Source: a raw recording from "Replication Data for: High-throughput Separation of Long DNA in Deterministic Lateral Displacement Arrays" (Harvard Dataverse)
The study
The authors pump purified, dye-stained DNA of different lengths through a PDMS micropillar array (deterministic lateral displacement). By design, each pillar row is shifted slightly (1/50 of the pitch), so objects above a critical size (about 0.6 µm for hard spheres) should be pushed sideways while smaller ones follow the flow. They vary DNA length, concentration and flow speed. There are no cells or enzymes.

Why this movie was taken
It is one of many recordings, each at one pressure, used to measure where DNA leaves the array. Here phage lambda DNA (48.5 kbp) at 6 µg/mL, the lower of two concentrations, is driven at 100 mbar (about 1400 µm/s in the gaps). Sample enters along one side, beside DNA-free buffer. Grey is widefield fluorescence of YOYO-stained DNA; pillars are unstained. Outlet region, 10x, 1.6 µm per pixel, pitch about 18 µm, gaps 2.8 µm; flow inferred bottom to top. The excerpt is 220 consecutive frames, 101.7 ms apart, 18.82 to 41.10 s of a 60 s recording; when flow started is unknown. With 100 ms exposure, moving DNA is blurred and apparent pattern motion may be aliased.

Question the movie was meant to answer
How is the DNA distributed across the array width at the outlet at this pressure and concentration, and is that distribution steady?

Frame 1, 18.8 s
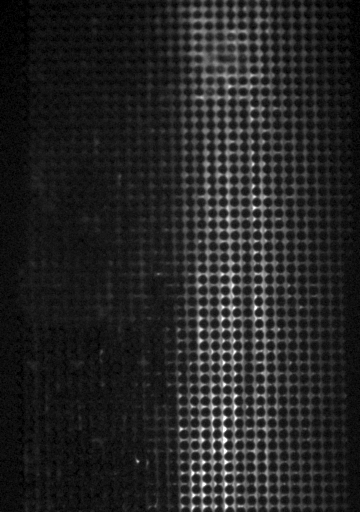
The system is a population of lambda DNA molecules carried through a pillar array, with no cells or enzymes, so their behaviour is polymer physics. At rest, each 48.5 kbp chain is a loose coil, known from other work to be roughly a micrometre across; its contour is about 16 µm, or longer with YOYO bound. In the 2.8 µm gaps, about 1400 µm/s should give shear rates near 1000 per second, probably stretching chains faster than they relax. Their effective size is therefore not fixed, and the 0.6 µm hard-sphere threshold may not predict whether pillars push them sideways. The experiment asks where they emerge and whether that position holds.

DNA is already reaching the outlet, mostly in a band about eight to ten lanes wide, just off the array's midline. The band falls off sharply toward the nearly DNA-free side but leaves a dimmer shoulder reaching the opposite margin, so the distribution is broad and asymmetric. DNA is also uneven within the band: some lanes are brighter than their neighbours. Fluid that moves at 1400 µm/s in the gaps must slow in the wider spaces between rows, averaging about 500 µm/s, so a chain carried with it crosses nearly three pitches per exposure and this is mostly a blurred population signal. One frame cannot show steadiness or, without the inlet, displacement.

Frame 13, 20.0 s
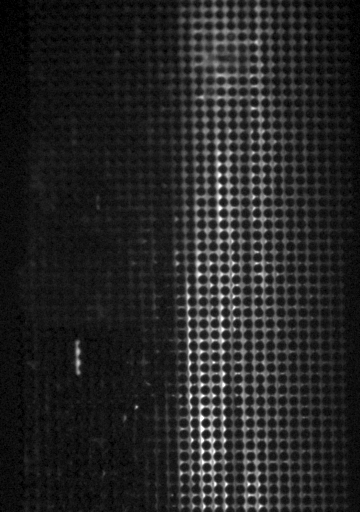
The DNA band holds its position while its contents fluctuate: both margins stay in nearly the same lanes, but stretches of locally concentrated DNA drift downstream and brighten different lanes. Their leading ends advance three to four pitches per 0.2 s, about 330 µm/s, and can be followed from one exposure to the next. Uneven supply or collective interaction among chains could cause this, but the frames do not distinguish them.

On the nearly DNA-free side, a bright object, probably a DNA aggregate, travels toward the outlet, confirming the inferred flow direction. Its streak spans about three pitches and matches its frame-to-frame travel, giving roughly 500 µm/s. That is what the fluid itself should average once the wider spaces between rows are counted with the 1400 µm/s gaps, so the aggregate is simply carried along.

Nearer the band, a compact spot advances only about five pitches in 1.2 s and briefly appears curved. It may be DNA moving in the slow fluid along a wall or sticking intermittently to pillars.

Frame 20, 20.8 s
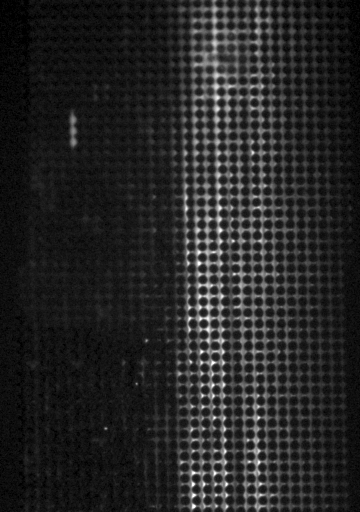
Two transport modes stand out beside the steady band. The probable aggregate covers about 21 rows in 0.7 s (roughly 510 µm/s), staying in one lane as that lane drifts almost half a pitch toward the nearly DNA-free side. DNA that merely follows the flow should change lane about once in 50 rows, and the aggregate has kept its lane for about 34 since it entered, which suggests bumping, as expected above the critical size, without proving it.

Near the band margin, small DNA objects instead stop and go. One stays beside a pillar for at least two exposures and then moves on, and others pause or form faint arcs. Their compactness over 100 ms means they truly are slow, favouring the slow fluid between successive pillars, snagging or transient adsorption.

The band's margins hold while a dense stretch moves downstream and more DNA fills lanes behind it. This pattern travels at roughly 200–350 µm/s, slower than the aggregate. It may be a density wave, although elastic DNA waves are known from far denser solutions (400 µg/mL, about four times overlap, PMC10893274); slower flow in the DNA-rich lanes could explain it too.

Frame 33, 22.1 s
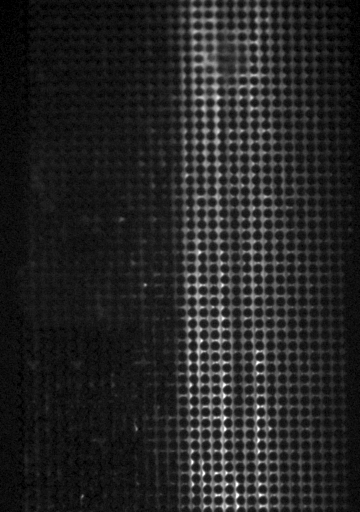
The DNA band keeps its lateral position while its internal pattern is rearranged. Both margins stay in the same lanes, but dense patches along the sharp margin thin out, and the dense lanes upstream separate into two groups with a dimmer strip between. In the group farther from the sharp margin, the leading edge of a dense stretch advances only four or five rows in 1.3 s, roughly 60 µm/s, slower than the 200–350 µm/s elsewhere, so dense regions do not all move at one speed.

Just outside the band, one DNA object waits between two successive pillars until about 21.2 s and then continues in the neighbouring lane on the band side. On the nearly DNA-free side another waits about 0.4 s and makes the same sideways step, then speeds up. That is the zigzag step of objects following the flow through a tilted array (PMC7770818): each time the lanes shift past its streamline, the object must pass around a pillar through slow fluid. A pause therefore need not mean adhesion, although brief snagging could lengthen it. Slow streamlines beside the pillars could also hold dense regions back, leaving waves as only one possibility. The fast aggregate has left the field.

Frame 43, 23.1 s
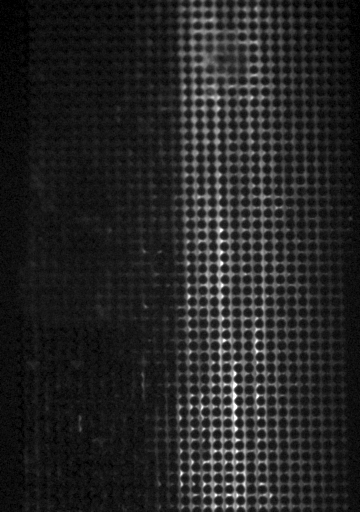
The DNA band now changes at its sharp margin as well as inside. At the upstream end, a dense stretch enters the lane just outside the previous edge, widening the band by about one lane; its front advances roughly four rows in 0.3 s, near 200 µm/s. The margin is therefore steady only to about one lane, so far.

Inside the band, DNA thins in the lanes near the sharp margin and concentrates in a single lane farther in, whose front climbs about ten rows in 1 s (about 180 µm/s). The denser lane beyond it advances only about three rows (about 50 µm/s). Neighbouring lanes carrying patterns at different speeds argue against one uniform plug.

Outside the band, one DNA object slows row by row, stays between two pillars for about 0.5 s, then curves into the next lane toward the band and streaks away. Its curved image is probably the path it traced around the pillar during one exposure. This repeats the zigzag step, so holding and release can come from the flow geometry itself, with adsorption or snagging possible but not required. Another object creeps four rows in 0.8 s, then covers three in 0.2 s.

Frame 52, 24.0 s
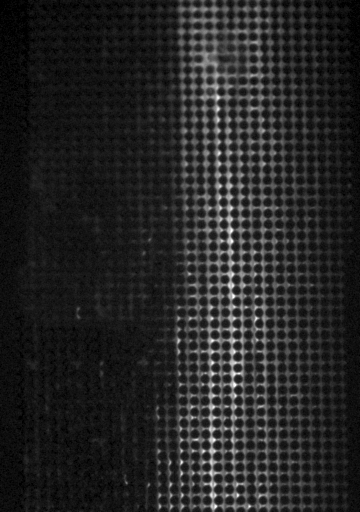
The DNA band broadens again at its upstream end, so my one-lane limit on margin steadiness was too tight. DNA now fills two more lanes on the sharp side, about three beyond the original edge, while the dense front in the first added lane has moved some eight rows downstream (about 150 µm/s). The extra DNA enters from upstream rather than visibly crossing between lanes here, suggesting a fluctuation that began earlier, in either the sample supply or lateral transport.

Within the band, the concentrated lane's front advances about 15 rows (300 µm/s), and another dense front behind it, nearer the sharp margin, covers about 10 rows in 0.6 s. A dense lane on the far side creeps only about three rows, again arguing against a uniform plug.

On the nearly DNA-free side, one DNA object first streaks ahead, then slows to about 160 µm/s and forms a compact arc. At that speed it moves about one row per exposure, so the arc is probably its path along a pillar's side rather than a bent chain: it has come onto a slower streamline closer to the pillars.

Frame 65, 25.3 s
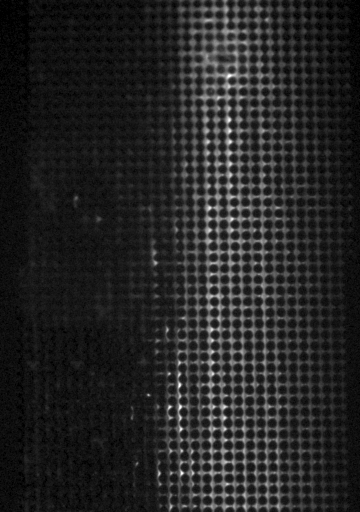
The widening of the DNA band moves downstream as a staggered front, while upstream the dense core thins and the profile flattens. Fronts in the two outermost added lanes advance about 15 and 11 rows in 1.3 s (roughly 200 and 160 µm/s), reaching mid-field. The core's concentrated stretches pass downstream and leave thinner, more even DNA behind. Near the outlet the sharp-side lanes also thin, so the exit profile is not steady even at this one pressure.

The added lanes hold separate DNA objects travelling in file; the second is led by one traceable at about 165 µm/s. Their blur stays near one row, so this slowness is not aliasing. I therefore temper my wave interpretation: margin fronts are trains of slow objects, probably on streamlines close to the pillars, though waves remain possible in the dense core.

On the nearly DNA-free side, two objects creep along their own lanes at about 125–150 µm/s. A third slows over several rows, waits about 0.5 s between two pillars, then enters the next lane toward the band and speeds off, another zigzag step.

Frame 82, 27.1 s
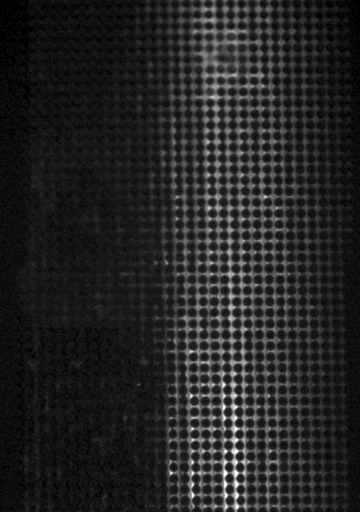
The DNA band's widening proves transient upstream: the densest DNA rebuilds in the core, and the supply to the outermost lanes stops. The widening instead arrives at the outlet, where the sharp edge moves out by about one lane as DNA spreads into the sharp-side lanes and the earlier bright core lane evens out. It crosses some 30 rows in roughly 3 s, matching the slow margin objects.

The outer dense stretch moves about 10 rows in 1.2 s (150 µm/s), but shortens from roughly ten rows to two. Its rear closes in faster than its front advances, so it is not a rigid cluster. Besides the ended supply, some DNA at its rear waits between pillars for up to about a second and does not go on in the same lane, so part of the stretch probably drains into the next lane toward the band.

In the core, two adjacent lanes fill with concentrated DNA, which advances about eight rows in 0.6 s (240 µm/s). On the nearly DNA-free side, the two slow objects now move at about 200 and 260 µm/s, one overtaking the other in a separate lane, so speed depends on the streamline each occupies.

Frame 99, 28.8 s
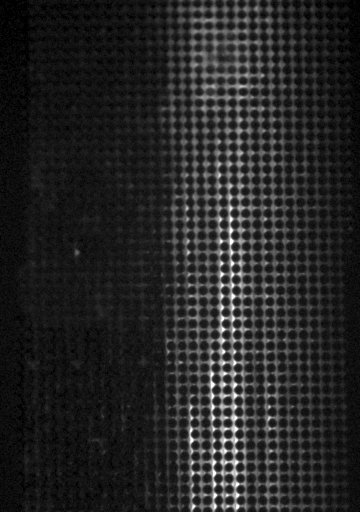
The DNA band is concentrating into a narrow core again, and the two dense core lanes have extended from near the upstream edge to past mid-field. Their leading front advances about 18 rows in 1.7 s (roughly 200 µm/s). A third lane on their sharp side then fills at a similar speed, while DNA in the next dense lane outward advances more slowly, near 130 µm/s. The outermost dense stretch shrinks to one compact spot, and the upstream margin retreats by about another lane. Meanwhile the earlier broadening persists at the outlet, where sharp-side lanes stay bright. The exit profile therefore probably repeats upstream fluctuations with a delay of seconds, through uneven supply or collective chain interactions.

On the nearly DNA-free side, a DNA object travels about 23 rows in 1.4 s, slowing from roughly 340 to 250 µm/s as it becomes more compact. It keeps its lane, which drifts almost half a pitch outward; but DNA following the flow would change lane only once in about 50 rows, so this stretch is too short to show bumping. Its slowing more likely reflects a shift toward a slower streamline nearer the pillars.

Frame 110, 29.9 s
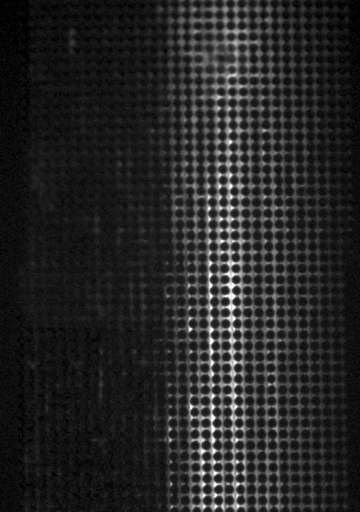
The DNA band's narrow core now carries its concentration into the outlet region, while fresh broadening begins upstream, so the exit profile is still changing. The third core lane fills about 15 rows in 1.1 s (240 µm/s), and the core's middle lane then thins between two dense neighbours. On the sharp side, the next dense stretch advances only about seven rows (115 µm/s). Behind it, DNA fills the lane between it and the core and reappears about two lanes farther out, reversing the recent retreat. These repeated swings argue against a one-off disturbance, though fluctuating supply and collective chain interactions remain indistinguishable.

Just outside this new edge, two compact DNA objects stay beside pillars for at least 0.1–0.3 s, in slow fluid between rows or briefly snagged.

On the nearly DNA-free side, the tracked object speeds up from roughly 230 to 400 µm/s. Its lengthening streak matches its travel per exposure, so its earlier compactness probably reflected slow motion rather than chain recoil. It has now crossed about 40 rows without leaving its lane, where DNA following the flow would probably have stepped across, so it may be partly bumped.

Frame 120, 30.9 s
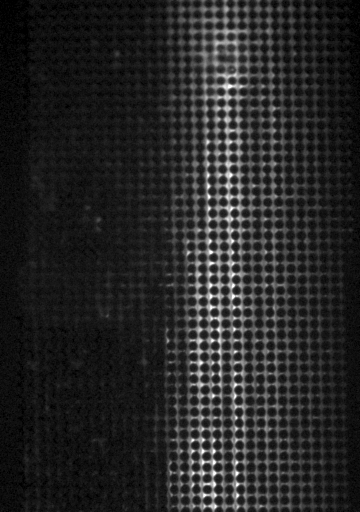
The DNA band again shifts its densest flow toward the sharp margin. A lane on the sharp side of the two dense core lanes fills steadily, its front advancing about 15 rows in 1.0 s (270 µm/s), so the core broadens around mid-field. The next stretch outward leads it but gains only about four rows (75 µm/s), so the faster lane is catching up. A further dense stretch enters upstream on the same side, so the swings continue and the exit profile is unlikely to settle soon.

At the very edge, a compact DNA object advances about eight rows (140 µm/s), alternating between spots and arcs and nearly stalling once. At about one row per exposure, blur along the pillar sides would give those shapes, so it need not be a draped chain.

On the nearly DNA-free side, a fast DNA streak comes up behind a slower compact object already in the same lane. The two sit one row apart for about 0.2 s; then one runs on at roughly 200 µm/s while the other stops between two pillars for about 0.4 s and edges toward the band-side lane. Two separate objects on different streamlines explain this, without a cluster splitting.

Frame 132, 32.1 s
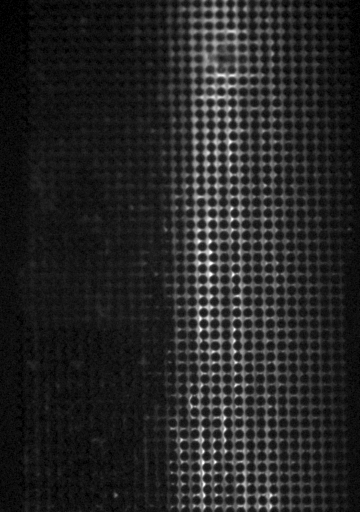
The DNA band's dense core moves toward the outlet, and a thinner supply follows it. The two dense sharp-side lanes lose their bright stretch upstream and keep it around mid-field, while near the outlet the densest DNA shifts about one or two lanes toward the sharp margin. This supports my idea that the exit profile repeats upstream swings after a delay, though their cause remains open.

Behind the core, the DNA breaks into short patches. In the dim lane that had separated the dense lanes, a new front advances about four rows in 0.4 s (180 µm/s), while an arc-shaped front nearer the sharp margin manages only about 110 µm/s. DNA is therefore redistributing among lanes at unequal speeds again.

The edge object keeps advancing at about 150 µm/s over ten rows, consistent with a path close to the pillars. On the nearly DNA-free side, the held piece slips around its pillar into the neighbouring lane toward the band at about 31.0 s and creeps on there, faint but gathering speed. It was therefore changing lane with the flow, not necessarily attached. Its companion accelerates from roughly 200 to 300 µm/s.

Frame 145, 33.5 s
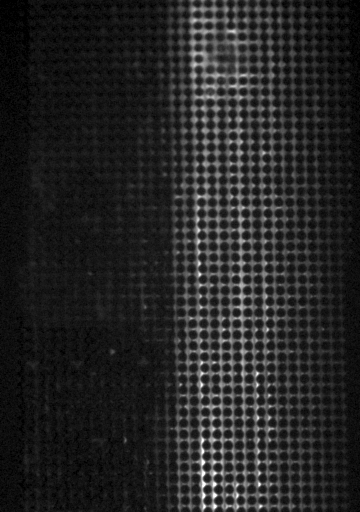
The DNA band loses its dense core and becomes more even across its lanes, before the next concentrated supply enters. Around mid-field the two bright core stretches give way to thinner DNA, with only modestly brighter lanes remaining. At the outlet the densest DNA shifts toward the sharp margin and weakens, so the exit profile is still changing.

Upstream, new DNA arrives in separated lanes. On the far side of the core, one dense front advances about 16 rows in 1.1 s (260 µm/s), while a neighbouring lane fills behind it at roughly 180 µm/s. By 33.5 s two adjacent sharp-side lanes are concentrating again. This renewed swing fits fluctuating supply or collective chain interactions, and still does not separate them.

On the nearly DNA-free side, a compact DNA object covers 13 rows in 1.4 s at a steady 165 µm/s, without visible stalling. It keeps its lane, but over so few rows DNA following the flow would usually do the same, so this does not show bumping. Its speed, a third of the fluid's average, suggests a streamline near the pillars.

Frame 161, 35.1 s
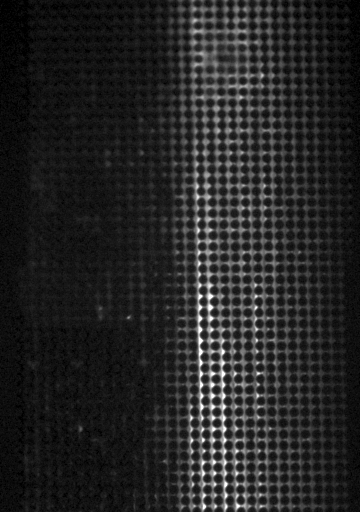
The DNA band forms another dense core on its sharp side, so the alternation between even and concentrated profiles continues. The outermost of the two concentrating lanes leads, its front advancing about 14 rows in the first 0.8 s (roughly 310 µm/s). The next lane inward follows at about 200 µm/s, and a third fills behind it. Farther across the band, a dense stretch gains only about eight rows in 1.6 s (90 µm/s). Late on, DNA also concentrates in the lane just outside the core, creeping at a similar slow speed. The core has not reached the outlet, where a broader, weaker profile persists. Uneven supply or collective interactions among chains could still explain this.

On the nearly DNA-free side, one compact object advances 11 rows at about 150 µm/s, stalls for roughly 0.3 s between two pillars and moves over toward the band, beginning another zigzag step; such stops keep ending in a step to that side, as flow through a tilted array predicts and random snagging would not. Another keeps moving at about 200 µm/s and has held one lane for some 30 rows, so it may be partly bumped.

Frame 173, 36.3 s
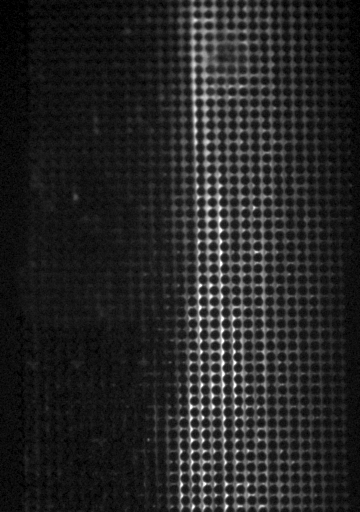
The DNA band delivers its dense core to the outlet as a narrow peak, while its upstream part broadens again. In the leading sharp-side lane the densest part covers about 20 rows in 1.2 s (roughly 290 µm/s), speeding up toward the exit. Upstream that lane thins, leaving a finite dense stretch, so the exit profile again follows an earlier upstream swing after a delay.

Behind it, dense DNA shifts inward: the third core lane fills about 15 rows (230 µm/s), and the next lane follows at a similar speed. At the same time DNA fills one lane outside the core at about 160 µm/s, and another farther out near the upstream edge. Simultaneous filling on both sides argues against a simple sideways shift of the band, but still fits either fluctuating supply or collective interactions.

On the nearly DNA-free side, one object slows from roughly 400 to 230 µm/s while another speeds up from about 200 to 340 µm/s, each within its own lane. Opposite changes at the same time rule out a change in driving flow; the objects more probably drift between fast streamlines in mid-gap and slow ones beside the pillars. The object that stalled earlier now streaks away in the lane nearer the band, completing its step.

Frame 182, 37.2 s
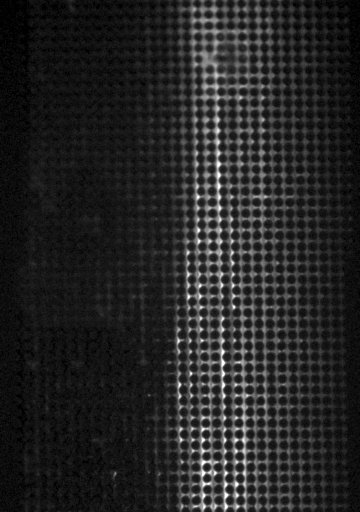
The DNA band loses its narrow exit peak, and dense flow two lanes farther in approaches the outlet, so the exit profile shifts inward rather than settling. The rear of the sharp-side stretch clears the outlet by about 36.9 s. The inner lane's front then advances about nine rows in 0.9 s (180 µm/s), carrying the inward swing seen upstream earlier. A neighbouring dense stretch now ends abruptly, with thinner DNA behind it, so concentrated DNA travels as finite packets. Meanwhile the sharp edge widens at mid-field, its outer lane filling at about 200 µm/s, while upstream the densest DNA is already returning to the core.

One small DNA object just outside the band advances four rows in short steps with pauses of about 0.1 s, averaging 80 µm/s, as it lingers in the slow fluid between rows or catches on pillars. On the nearly DNA-free side, another accelerates from roughly 270 to 400 µm/s and leaves the field having crossed about 45 rows in one lane. DNA following the flow would usually have stepped across by then, so this one was probably bumped at least part of the way. A newly arrived object creeps at about 100 µm/s.

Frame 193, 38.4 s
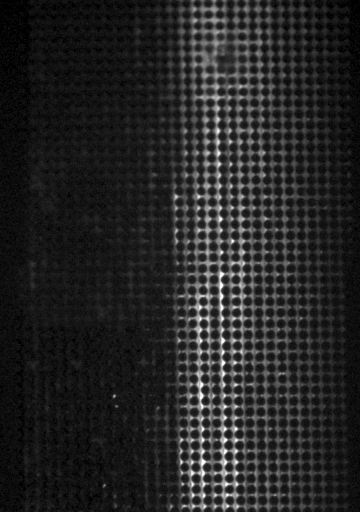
The DNA band's inner peak at the outlet eases but does not disappear: its lane stays the brightest there while neighbouring sharp-side lanes gain a little, and another split core approaches from upstream. At the sharp margin, the added outer lane's front advances about 12 rows in 1.2 s (180 µm/s), bringing the widening closer to the exit. Behind, dense stretches on either side of the bright middle lane each advance about 15 rows (225 µm/s). Neighbouring lanes can therefore carry concentrated DNA at similar speeds, though this leaves uneven supply and collective chain interactions unresolved.

On the nearly DNA-free side, the slow object keeps creeping at about 105 µm/s and ends as two adjacent spots, each stopped between successive pillars and displaced toward the band-side lane. They may be two molecules in file or one chain spanning a pillar; either way the stop looks like the start of a zigzag step. Farther out, a faint streak travels at roughly 400 µm/s, so the slow fluid beside the pillars, rather than weaker overall flow, probably delays the first.

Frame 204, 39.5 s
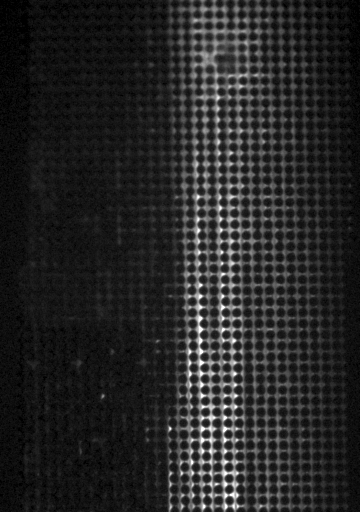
The DNA band carries its widened sharp margin out through the exit, so the outlet profile broadens again. The front of the added outer lane covers about nine rows in 0.7 s (roughly 230 µm/s), and by 39.5 s that lane is modestly filled at the outlet. Behind it the mid-field edge moves back, so the widening was a finite packet. The dense core follows as two parallel groups, its sharp-side lane advancing near 150–200 µm/s.

Upstream, DNA enters one lane outside the current edge as a file of separate objects. The first creeps only about three rows in 0.7 s (80 µm/s) while others enter behind, so this front too is probably set by slow streamlines near the pillars.

On the nearly DNA-free side, the two paired spots leave in turn: the rear one slips into the band-side lane at about 38.7 s and the front one follows by 38.9 s, both then streaking away near 430 µm/s. The shared sideways step and sharp speeding-up fit two molecules changing lane with the flow, though one long chain sliding around is not excluded. Another object advances at 130 µm/s within its own lane.

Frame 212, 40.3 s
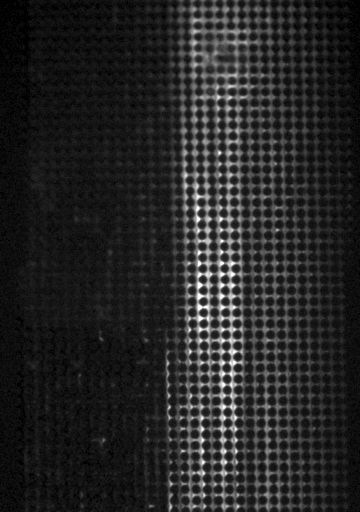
The DNA band starts to narrow at the outlet again while a new widening travels up its sharp margin, so the exit profile stays unsteady. The lane that filled at the outlet last time dims as its finite packet leaves. Upstream, the front in the new outer lane advances about 6.5 rows in 0.8 s (150 µm/s), with several more DNA objects following it in file along the lane. Faster movers behind a slow leader fit objects on different streamlines within one lane, though a concentration wave remains possible.

The two core groups carry their densest stretch to mid-field, and thinner DNA follows upstream, suggesting the next drop in concentration at the outlet.

Just outside the band, one DNA object stays beside a pillar for about 0.2–0.3 s, curves around it, then can no longer be followed, perhaps because it speeds up in the next lane. On the nearly DNA-free side, two objects creep at about 120 and 135 µm/s, and another arrives behind them, so slow transport close to the pillars apparently persists even among isolated DNA.

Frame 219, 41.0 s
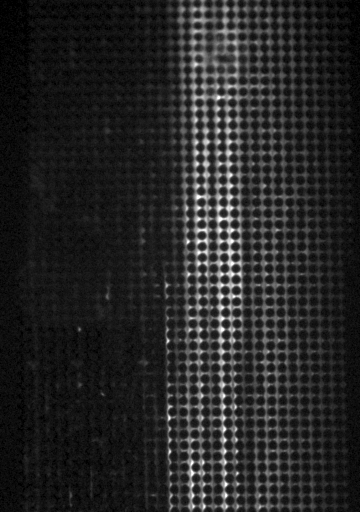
The DNA band continues two opposite changes at once: it narrows at the outlet while its sharp margin widens upstream. The new outer lane's front advances about six rows in 0.6 s (roughly 180 µm/s), with further separate DNA objects behind it. In the core, the dense stretch moves on with thinner DNA following, although one lane pair on the sharp side begins to concentrate at the upstream edge, suggesting another packet.

On the nearly DNA-free side, one object lingers between two pillars for about 0.3 s, then stretches as it moves off toward the band-side lane, one more zigzag step to the same side. Two others creep at about 130 µm/s.

By the end of the excerpt, the DNA stays in a broad, asymmetric band. At the outlet its sharp edge has wandered by about one and a half lanes and its brightest lane mostly within four, without settling, yet the band's centre has stayed within about one lane because the lanes rise and fall largely independently. The mean exit position is therefore robust, whereas the detailed profile needs averaging over time; what concentrates DNA in particular lanes remains unresolved.

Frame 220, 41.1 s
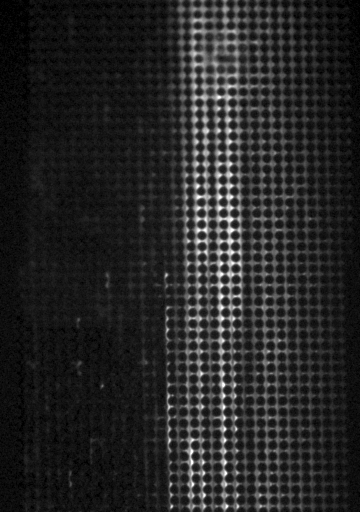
The DNA band keeps its overall profile over this single exposure, while DNA already inside it moves on. The new outer lane's front advances about one row (roughly 180 µm/s); its head is a separate, compact piece of DNA. A dim gap follows it, and the DNA behind that gap also advances about one row. The lane's leading part is thus a train of discrete DNA molecules or clusters, which favours slow objects moving close past the pillars over a smooth concentration wave at this margin.

Upstream, the concentrating sharp-side lane pair extends downstream by about two rows (near 350 µm/s), so another packet does seem to be entering the core. On the nearly DNA-free side, isolated DNA continues at unequal speeds, about 100–300 µm/s, consistent with objects occupying different streamlines between mid-gap and pillar wall. The recording ends with the exit distribution still fluctuating.

